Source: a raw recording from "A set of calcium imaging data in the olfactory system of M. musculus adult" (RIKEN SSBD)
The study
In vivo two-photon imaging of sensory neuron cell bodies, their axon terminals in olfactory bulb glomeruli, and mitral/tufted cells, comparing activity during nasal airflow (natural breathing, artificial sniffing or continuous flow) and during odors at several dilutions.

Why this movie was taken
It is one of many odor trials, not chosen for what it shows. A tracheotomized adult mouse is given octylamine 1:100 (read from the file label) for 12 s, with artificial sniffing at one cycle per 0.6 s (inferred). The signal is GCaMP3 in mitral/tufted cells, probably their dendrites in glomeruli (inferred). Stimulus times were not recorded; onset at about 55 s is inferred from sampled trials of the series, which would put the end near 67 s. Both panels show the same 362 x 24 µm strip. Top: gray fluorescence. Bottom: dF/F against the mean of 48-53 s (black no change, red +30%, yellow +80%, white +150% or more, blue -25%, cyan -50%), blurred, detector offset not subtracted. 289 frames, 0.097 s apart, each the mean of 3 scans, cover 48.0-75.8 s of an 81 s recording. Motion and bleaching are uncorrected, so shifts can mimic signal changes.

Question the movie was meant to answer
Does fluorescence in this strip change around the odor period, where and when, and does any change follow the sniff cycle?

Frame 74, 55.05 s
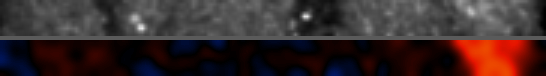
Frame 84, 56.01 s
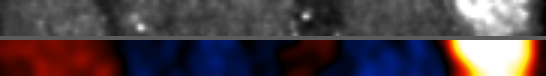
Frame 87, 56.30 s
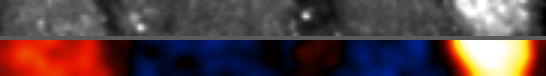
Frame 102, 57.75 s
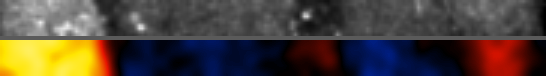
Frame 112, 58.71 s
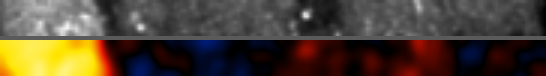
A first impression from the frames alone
The strongest glomerulus loses its calcium within about 2 s of odor onset and stays silent, with no rebound at the inferred odor end. Seen: GCaMP3 jumps in one 0.1 s frame at 55.05 s, averages about 120% above baseline by 55.24 s and ripples at sniff spacing. From about 56.6 s it falls with a half-time near 0.35 s to baseline by 58.8 s. No sniff ripple appears during the fall, and there is no recovery or offset event near 67 s. The first glomerulus is still rising, so total odor loss or a strip-wide focus shift does not fit. Known: odor adaptation and bulb inhibition can shorten responses, and strongly driven sensory neurons can enter depolarization block. Inference: the near-complete shutdown looks more like block of the sensory neurons or a threshold inhibitory switch than graded adaptation. Block should perhaps give a rebound as odor clears, and none is seen.

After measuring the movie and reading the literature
Strongest smell unit quits after three sniffs
In one mouse smelling one odor for an inferred 12 seconds, the most strongly activated cluster of output-cell branches gave a large response lasting about three sniffs, then returned to its resting level and showed no detectable later response, in four of four trials, while neighboring clusters kept changing.

The cause of this shutdown could not be tested: no sensory-terminal recording, dilution series, odor trace or blank was available. What follows rests on one glomerulus in one mouse, four trials.

A glomerulus is where sensory neurons carrying one receptor meet the dendrites of their output cells. In this strip the rightmost one answers first and most strongly. It rises within 2-3 frames at about 55 s, carries sniff-spaced peaks near +150%, falls by half at 57.07 s and reaches baseline by about 58.8 s. The reader was right, except that the half-time is 0.3 s early in the fall and 0.4-0.5 s later.

This repeats in 4 of 4 trials: duration is 1.8-2.0 s, amplitude agrees within about 5%, and onset follows each trial's sniff phase with 0.015 s scatter. Processing does not produce it. Pixels that never clip give the same peak and fall, no frames repeat, landmarks hardly move at that moment and the resting texture returns (correlation 0.93-0.98). Three-scan averaging only blurs the rise.

Afterwards the signal stays within 2% of rest up to 66.5 s. Synthetic sniff responses of 4-6% of peak would have been visible in the fall. Near 67 s the middle region steps up by 6-7% in every trial and the far glomerulus by 0.2% at most, which supports odor lasting about 12 s and makes the missing rebound a meaningful negative. The first glomerulus is a weaker control, because its step depends on the window.

Three results go against a switch. Drive declines across the first three sniffs in 4 of 4 trials. Whether it is zero at the fourth depends on the assumed calcium decay: none at 0.6 s, but a quarter to a third of the third sniff at 0.3 s. And this glomerulus has no clear sniff signal before the odor, so it has returned to rest and is not shown to be inhibited.

My best explanation is rapid adaptation of the sensory input (about 0.55), with depolarization block a minor part of that. Bulbar inhibition or output-cell adaptation (about 0.3) and a brief odor overshoot (about 0.1) remain. The nearest paper opened, PMC8059884, shows inhalation-driven glutamate input becoming highly adapting at high concentration in some glomeruli; PMC8474650 shows output adapting with stable input. A 2009 paper by Lecoq and colleagues, whose title names peripheral adaptation at high concentration, could not be opened. The source paper was not found, so its figures may already plot this. I regard it as a clean, repeated example of a known kind of response.

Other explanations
1. Bulbar inhibition or output-cell adaptation (presynaptic GABAB, periglomerular, granule). For: output declines over repeated pulses with stable input in PMC8474650; neighbors show an early dip (4 of 4 in the third glomerulus, -6 to -14%), so inhibition is present in the strip. Against: no consistent fall below baseline in the far glomerulus, though that test is weak. About 0.3.
2. Depolarization block of sensory neurons (the reader's idea; 0.15, inside the 0.55). For: OMP-knockout receptor neurons fire for 1.7 s and are then suppressed for 4.7 s (PMC7198493). Against: that is a mutant under puff stimulation; no rebound as odor clears; decline across the three sniffs looks graded; no dilution data.
3. Brief concentration overshoot at odor onset that only a low-affinity glomerulus detects. For: no odor trace; early arrival and sniff-locked repeats are also expected. Against: it responds first and strongest; other regions change for 12 s, but they could follow a lower sustained level. Not excluded; about 0.1.
4. Focus shift, motion, bleaching or display. Against: 4 of 4 sniff-locked repeats, unclipped pixels agree, landmarks still at the time of the fall (at most 0.45 display px), texture returns. A momentary axial shift during the burst itself cannot be tested by texture. About 0.02.
5. GCaMP3 nonlinearity exaggerating abruptness. Probably contributes; can hide a graded decline, cannot create the return to baseline.

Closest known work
NEAREST OPENED: PMC8059884 (passages). Glutamate onto mitral/tufted tufts: steady inhalation-driven transients at low concentration become highly adapting at high concentration in some glomeruli. Same: glomerulus-specific rapid loss of inhalation-driven signal. Differs: glutamate sensor, 4 s odor, 2 Hz inhalations, no full stop after three sniffs described in the passages read. Left as new: only this one example of near-complete loss during an inferred 12 s odor.
NOT OPENED: Lecoq, Tiret and Charpak 2009, 'Peripheral adaptation codes for high odor concentration in glomeruli' (PMC6666444, not in the open collection); by title probably closer still, so novelty is not claimed.
PMC4585128 (opened): GCaMP2 habituation after 30 s odor traced to reduced peripheral input. Differs: later test pulses, partial loss.
PMC8474650 (opened): output declines over pulses with stable input; supports the bulbar rival.
PMC7198493 (opened): OMP-knockout receptor neurons, 1.7 s burst then suppression. Differs: mutant, tissue preparation.
PMC6045664 (opened): Ano2 and Na-channel inactivation proposed to limit receptor-neuron spikes at high concentration.
PMC5890244 (opened): strongest ligand gives an early stereotyped excitatory transient in sister cells. Differs: spikes, different time scale.
PMC3610170 (opened): habituation needed to predict sniff-by-sniff responses in awake mitral/tufted imaging.
PMC7073388 (opened): homologous glomeruli share response time courses; no such early stop in the passages read.

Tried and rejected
Motion, sustained local focus change, duplicate frames, clipping: rejected as cause; never-clipped pixels give the same time course, and five column bands fall together within 0.1 s in each movie. Sniff ripple in the fall: none consistent, detection limit 0.06-0.10 dF/F by injection. Sharp cutoff at the fourth sniff: not upheld, depends on assumed decay time. Offset rebound: absent in 4 of 4, middle region as positive control. Lateral release, with the third glomerulus freed when the far one stops: its recovery crosses +5% at 58.71, 58.42, 58.04, 58.62 s and correlates only 0.19 with the far half-fall (n = 4, too few to decide). Inhibition below rest: at most about -3% in movie 18 and none in the other three. Raw gray dF/F near 285% was scaled by 0.52 to match the dF/F panel.

